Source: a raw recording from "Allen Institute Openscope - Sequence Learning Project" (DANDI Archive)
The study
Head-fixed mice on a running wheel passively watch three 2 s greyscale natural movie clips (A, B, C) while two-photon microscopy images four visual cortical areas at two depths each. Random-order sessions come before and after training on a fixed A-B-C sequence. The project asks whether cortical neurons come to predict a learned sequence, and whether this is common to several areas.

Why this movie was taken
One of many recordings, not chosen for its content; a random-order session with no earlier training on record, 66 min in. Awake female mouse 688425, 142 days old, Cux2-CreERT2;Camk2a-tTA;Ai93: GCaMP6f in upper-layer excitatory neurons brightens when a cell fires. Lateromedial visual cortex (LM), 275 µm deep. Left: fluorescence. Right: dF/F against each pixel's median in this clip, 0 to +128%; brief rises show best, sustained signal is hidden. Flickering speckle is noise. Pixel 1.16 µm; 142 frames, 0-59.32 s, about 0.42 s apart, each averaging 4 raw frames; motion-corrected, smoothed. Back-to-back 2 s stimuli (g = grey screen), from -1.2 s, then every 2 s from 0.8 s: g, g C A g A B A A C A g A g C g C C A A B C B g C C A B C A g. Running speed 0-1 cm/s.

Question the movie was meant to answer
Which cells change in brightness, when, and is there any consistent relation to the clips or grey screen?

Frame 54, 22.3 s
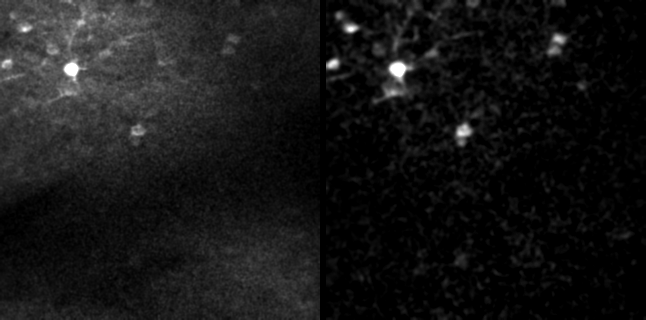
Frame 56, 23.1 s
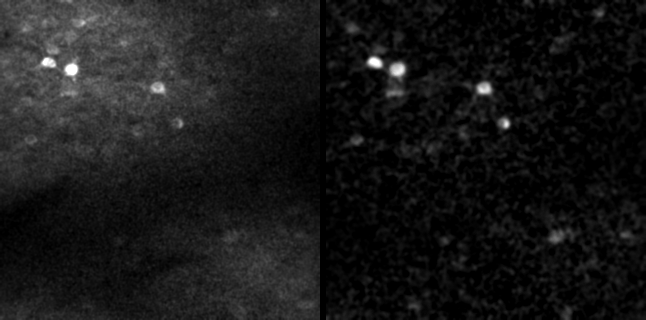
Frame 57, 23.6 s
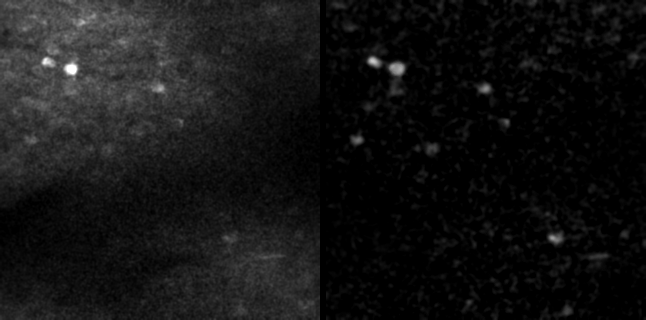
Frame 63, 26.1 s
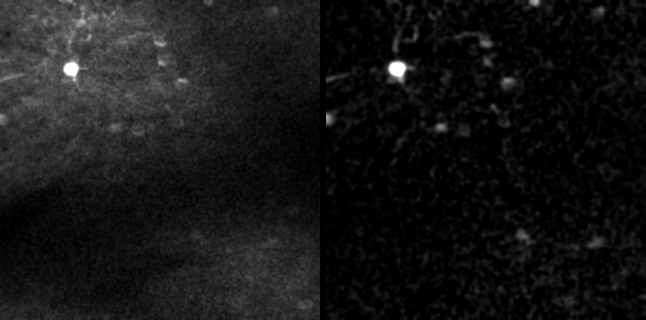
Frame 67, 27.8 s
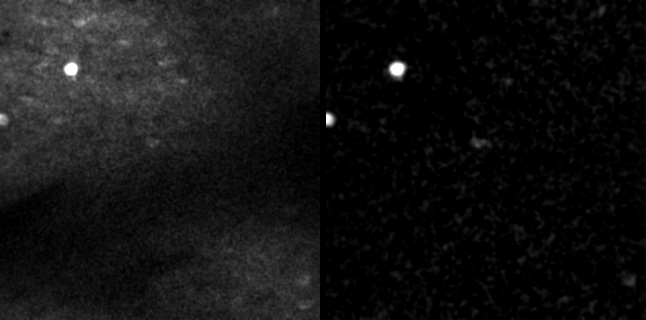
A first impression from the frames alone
Grey may recruit a small recurring ensemble, not one neuron. Seen by position matching across the sheets: with the brightest neuron, the corner soma is lit in grey at 21.9, 30.3 (faint), 45.4 and 59.3 s; the edge soma at 22.3 and 45.4 s; the distant soma at 22.3 and 30.3 s; the middle row cell at 0.0, 21.9 and 25.2-26.9 s. Note 10 judged that grey did not recruit a shared set, and the corner soma was filed under C. It also fires around C (5.0, 18.1-18.9, 47.1 s), so it is not exclusive to grey, and at 45.0 s it was faintly raised before grey. Inference: a partly overlapping group responds to loss of the movie or to uniform grey, or is wired together and enters shared spontaneous events. The grey at 6.8 s recruited a different set.

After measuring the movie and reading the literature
Grey screen wakes some cells, not a team
In one minute of mouse visual cortex, 10 of 82 active spots (about 4 expected by chance) fired mostly when the screen was grey, but they did not fire together more than separate preferences predict, and the nine that could be found six days later no longer preferred grey.

The first reader suspected that grey calls up a small recurring group around the brightest neuron. I separated two questions: do cells prefer grey, and do they fire together beyond that?

What could not be tested comes first. This is one minute with 8 grey trials; the full session, pupil and gaze are not available. The one direct repeat came out negative: in the same LM field six days later, 9 of 11 grey-preferring ROIs were in view and gave 2 grey and 7 clip events (p 0.71). The mouse was then running and trained, so state, learning and drift remain confounded. None of the 5 other movies shows a significant excess.

In this clip, the five cells are distinct somata at the stated places, but not equal members. The brightest has 5 of 5 onsets in grey, 0.5-0.9 s after onset, following A, B or C alike. The middle cell is 4 of 4 and the edge cell 2 of 2. The corner cell is 4 of 7 and once rose before grey; the distant cell is 2 of 4. None fired at the 6.8 s grey.

Grey preference extends beyond them: 10 of 82 ROIs against 3.6 by label shuffle, p 0.003, about 0.013 corrected for four labels. It survives without the strongest grey trials. It weakens at strict thresholds (p 0.04-0.053), in the reverse split-half (p 0.06) and without border ROIs (p 0.02). A-preferring cells are also in excess, so grey looks like one more stimulus.

The ensemble claim does not follow. Shuffling each cell's responses among grey trials leaves as many coincidences (109 against 107.7, p about 0.4). The named five alone give p 0.006, but shuffled data with best-picked partners match them 60% of the time, and all five light in 1 of 8 greys. A lax threshold gives p 0.027. The test would catch five coherent cells only 47% of the time, so a small ensemble is unproven, not excluded.

Processing: frame averaging (0.42 s) hides finer synchrony and can make staggered firing look simultaneous; display saturation exaggerates the brightest cell's persistence; the median-based dF/F panel chose ROIs, without using labels. Traces came from the fluorescence panel. Motion is at most 0.21 px and background steps are no larger at grey than at clips, so these did not produce the excess. A one-minute excerpt could overstate it.

Best account, inferred: separate grey or offset preferences, perhaps state-gated. PMC10849505 already reports a V1 subpopulation active about 300 ms after grey onset. What is left as new is a similar, unrepeated case in LM. The record reports no results.

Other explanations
1. Wired or recurrent ensemble (about 10%). For: five together at 20.8 s, four at 28.8 s; named five p 0.006; 3 SD threshold p 0.027. Against: best-quintet test p 0.17; whole-set p about 0.4; no repeat. Limit: the test catches 8 fully coherent cells 97% of the time, 5 only 47%, so five are not excluded.
2. State (arousal, rest, eye movement) gating which cells answer grey (about 15%). For: none of the five at 6.8 s; no repeat when the mouse ran. Against a mere slow bout: without greys 20.8-28.8 s the excess remains, p 0.001. Pupil and gaze unavailable.
3. Chance plus choosing (about 12%). For: 0 of 5 repeats; the matched cells fail; four labels could have been tried. Against: p 0.003 over all ROIs. It explains the corner and distant cells' membership.
4. Artefact (about 3%). Frame shifts are at most 0.21 px, equal in grey and clips (0.098, 0.088); dim-tissue background changes by -25 to +8 of 776 raw units at grey, no larger than at A or C, so stray light and motion do not make it. Bloom or dendrites of the brightest cell did inflate the count by 2 and were removed.

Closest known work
PMC10849505 (passages opened), the nearest: mouse V1 layer 2/3, two-photon, grating sequences with 800 ms grey gaps; a subpopulation was activated about 300 ms after grey onset (its Figure 6, by the text) and another ramped late in grey. Same: an upper-layer subset active at grey onset, before training too. Differs: V1, gratings, ordered sequences. Left as new: only that a similar subset appears in LM with random natural clips, in one clip of one mouse, unrepeated.
PMC8376248 (passages opened): spontaneous and evoked L2/3 ensembles, about half or more lasting across days, with a static blue screen and gratings; no clip-to-grey locking in passages read.
PMC11015011 (passages opened): ensembles that include neurons inactivated by their stimulus.
PMC12893793 (passages opened): V1 population code for mean luminance; blank screens between movies.

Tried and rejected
Thresholds 3-6 SD and a one-frame lag (preference p 0.002 to 0.053). Leaving out greys 20.8 or 20.8-28.8 s, merging duplicates, dropping border ROIs, motion and background. Within-trial co-activity of A- and C-preferring cells, also null (p 0.70, 0.55). Synthetic ensembles as positive control. Matched-cell repeat, negative. Clip-specific after-effect rejected: the brightest cell fires after A, B and C.

